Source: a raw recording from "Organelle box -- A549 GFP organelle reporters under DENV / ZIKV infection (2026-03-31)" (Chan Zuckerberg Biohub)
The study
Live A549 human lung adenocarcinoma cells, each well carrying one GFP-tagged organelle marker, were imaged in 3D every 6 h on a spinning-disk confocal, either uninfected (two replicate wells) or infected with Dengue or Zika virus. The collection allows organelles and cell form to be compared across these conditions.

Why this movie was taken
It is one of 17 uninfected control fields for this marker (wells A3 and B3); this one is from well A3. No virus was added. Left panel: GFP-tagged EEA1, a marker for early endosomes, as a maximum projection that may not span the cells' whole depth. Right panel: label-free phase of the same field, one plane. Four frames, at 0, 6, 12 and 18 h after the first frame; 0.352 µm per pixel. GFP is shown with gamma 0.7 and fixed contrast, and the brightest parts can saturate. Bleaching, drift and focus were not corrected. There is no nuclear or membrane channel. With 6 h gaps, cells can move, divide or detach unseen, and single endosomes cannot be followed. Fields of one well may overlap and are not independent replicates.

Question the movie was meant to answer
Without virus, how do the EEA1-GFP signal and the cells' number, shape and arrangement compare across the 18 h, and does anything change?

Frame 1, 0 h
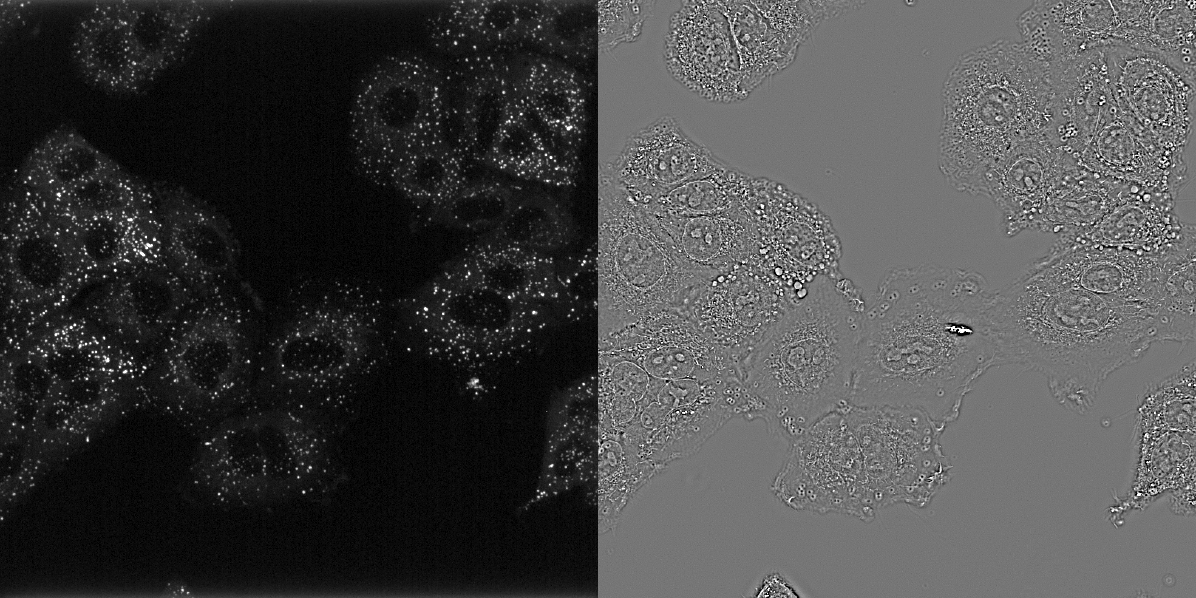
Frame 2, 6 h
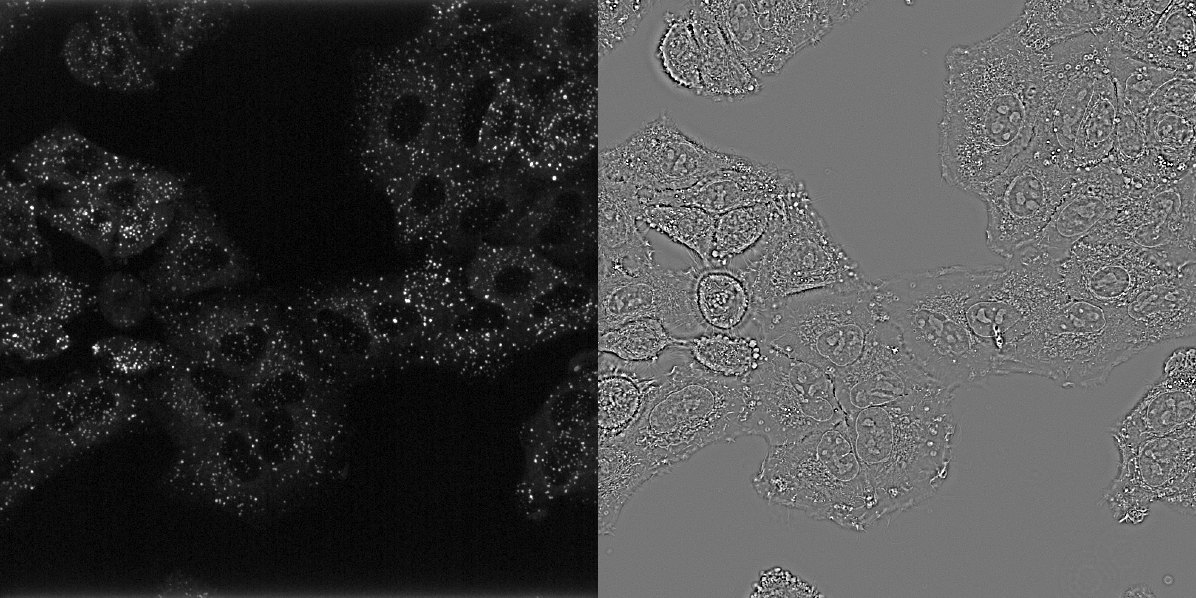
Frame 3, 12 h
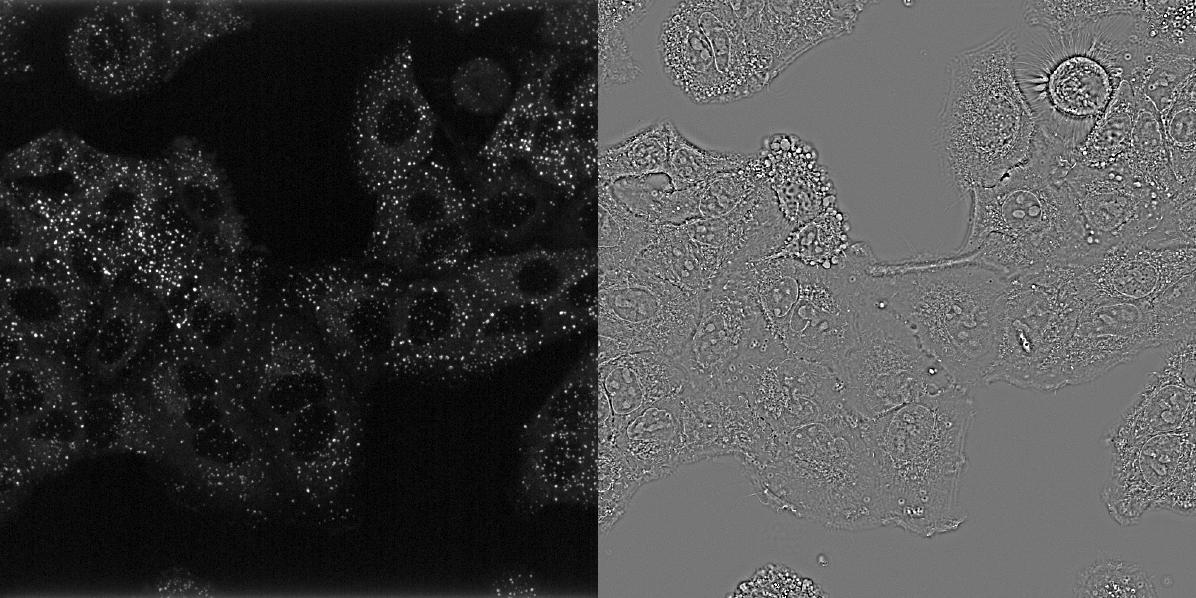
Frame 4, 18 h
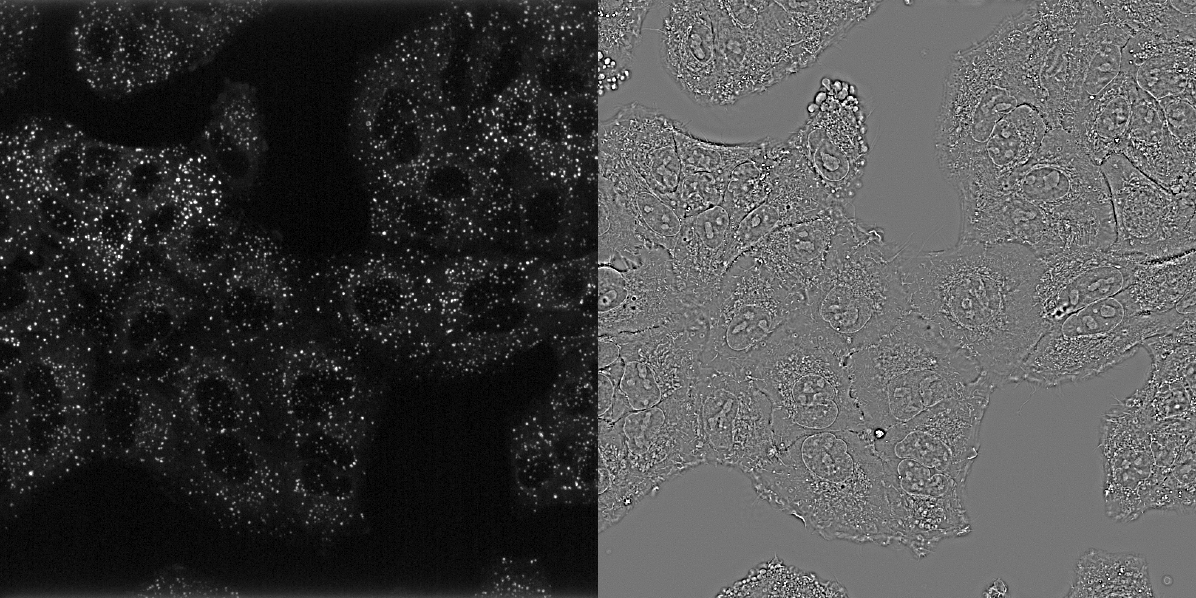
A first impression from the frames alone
Both rounded cells have diffuse EEA1-GFP with almost no bright endosomes. Seen: both clearly rounded cells show an even haze with few puncta, while flat neighbours at the same time points stay punctate. Known: EEA1 needs PI3P and Rab5-GTP on the membrane, and PI3P is reported to fall in mitosis. Inference: EEA1 may be released from endosomes as cells round for mitosis. Mitosis itself is not proven because no chromosomes are resolved, and puncta outside the projected depth could also be missed.

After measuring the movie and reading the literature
Rounded, probably dividing cells show dimmer endosome spots
In 7 of 9 measurable rounded lung cells (probably dividing, stage not proven), less of the early-endosome marker's light was in spots than in flat neighbours, but many weak spots remain, and neither the cause nor release of the marker into the cell fluid was tested.

Cells round up to divide, and their endosomes are known to disperse. Two rounded cells in this uninfected field seemed to lose their EEA1 endosomes; I asked whether that is real and whether EEA1 is released. Stage and cause cannot be tested here: there is no DNA stain, full-depth stack, total GFP or PI3P measurement.

The dimness is real but incomplete. The 6 h and 12 h cells hold 15 and 21 weak spots. About 19% of their projected GFP is punctate, against 40-43% in flat regions, below every sampled flat disc; bright spots are 0.4 and 0.9 against 3.5 per 100 µm². Across ten single rounded cells in six movies, 7 of 9 readable have a punctate share below the flat 5th percentile and 9 of 10 a lower median spot peak. But bright-spot density is that low in only 3 of 7 cells with a reference, and spot number is clearly reduced in only 3 of 9. One Zika-field cell and one Dengue-field edge cell lack the low share.

The projection could contribute: it may miss part of a tall cell, and thickness raises haze, which alone lowers the punctate share. It does not easily explain dim spots that are as sharp as equally bright flat-cell spots, or haze filling most of the outline. A compact cell beside the first and four small rounded paired cells keep bright spots, but their heights were not measured, and all pairs come from one Dengue field.

Division is likely, though unproven: spheres on retraction fibres, no visible nuclear outline, chromosome-like grains in the first, flat cells at both places later, and two adjacent nuclei at the second.

Release into the cytosol is not shown. Haze is above the flat median in 8 of 9 rounded cells, which would fit release, but it is equally high in the spot-rich pairs. At the first cell's place it is lower when round than before; at the Dengue single's place it is higher when round than afterwards. The first cell's place also held a dim-spotted cell before and after, the second shows no dip in spot peak, and the Dengue single's putative daughters stay dim, so cell-to-cell variation contributes.

Dispersed, smaller or EEA1-poorer endosomes plus geometry and cell differences fit best (about 50%). The record has no paper. The nearest opened paper reports EEA1 on vesicles in mitotic cytoplasm; a review says RAB5-positive endosomes decrease during mitosis, another that endosomes stay intact. EEA1 release is known after Vps34 inhibition. I found no measurement of EEA1 spot brightness through mitosis, but older primary papers were not opened. This is a small, ordinary case of a known kind.

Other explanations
1. EEA1 released to the cytosol by loss of PI3P or Rab5-GTP (first reader), about 15%. For: low punctate share; haze above the flat median in 8 of 9; haze at the DENV single's place falls from 45 to 29 and 34 after rounding; EEA1 leaves endosomes when Vps34 is inhibited (PMC8946653). Against: haze is equally high in spot-rich pairs (36-44, against 21-46 in the singles of), so thickness can explain it; A's place had haze 27 before and 21 when round; B 27 then 29; B3-4 38 then 38. Total GFP, PI3P and Rab5 not measured.
2. Projection depth or geometry alone, about 20%. For: the projection may miss part of a tall cell; thickness raises haze and so lowers the punctate share by itself. Against: spots in focus, haze fills most of the outline; spot peaks are also low; compact and paired rounded cells keep bright spots, but they are smaller and their height was not measured.
3. Low-spot cells or lineages alone, about 10%, and a likely contributor. For: a check values above for A, B and the DENV single. Against: uninfected2_4 place goes from median peak 34 to 67, bright 0.7 to 5.1 (may include neighbours).
4. Dying or detaching cells, about 5% for A and B. The shrunken ZIKV_7 f3 cell differs: very high haze (113.5), weak spots.
5. Saturation, bleaching, display: rejected; same-frame neighbours are bright and the spots are far below saturation.

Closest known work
Nearest opened: PMC6163544: U2OS; EEA1 and RAB5 overlap on vesicles dispersed in the mitotic cytoplasm, less on spindle vesicles. Same: EEA1 vesicles persist in mitosis. Differs: no whole-cell EEA1 spot brightness or haze in the passages read. Left as new: only a small, live A549 measurement of dimmer EEA1-GFP spots in rounded cells whose stage is unproven.
PMC4756281 (opened): review; early endosomes disperse at mitotic entry, RAB5-positive endosomes decrease as mitosis progresses (citing Serio 2011, Lanzetti 2012), phosphorylated RAB4 goes to cytosol. About RAB5/RAB4, not EEA1.
PMC6664238 (opened): review; endosomes separate and redistribute in prophase and are thought to remain intact in mitosis (citing Bergeland 2001).
PMC8946653 (opened): Vps34 inhibition releases EEA1; drug, not mitosis.
PMC3924242 (opened, no match for EEA1/endosome; abstract): clathrin endocytosis shuts down in early mitosis.
PMC7138195 (opened): autophagy initiation repressed in mitosis; not EEA1.
Bergeland 2001, Dunster 2002, Serio 2011 not opened, only seen as citations.

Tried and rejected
Haze as evidence of release: mixed, not decisive. Out-of-focus blur: not supported by the pooled sharpness test with blurred control, weakest for A (5 spots) and the DENV single. 'Any compact cell loses spots': not so in the compact cell beside A and the rounded pairs. 'Almost no spots': softened to dim spots. A virus effect cannot cause A and B, which are uninfected, but could affect the pairs, seen only in the DENV field. Colour overlay in a check was spoiled by integer wrap-around and not used; redone in a check. Flat discs include nuclei and thin edges, so they are an imperfect reference, especially for haze.

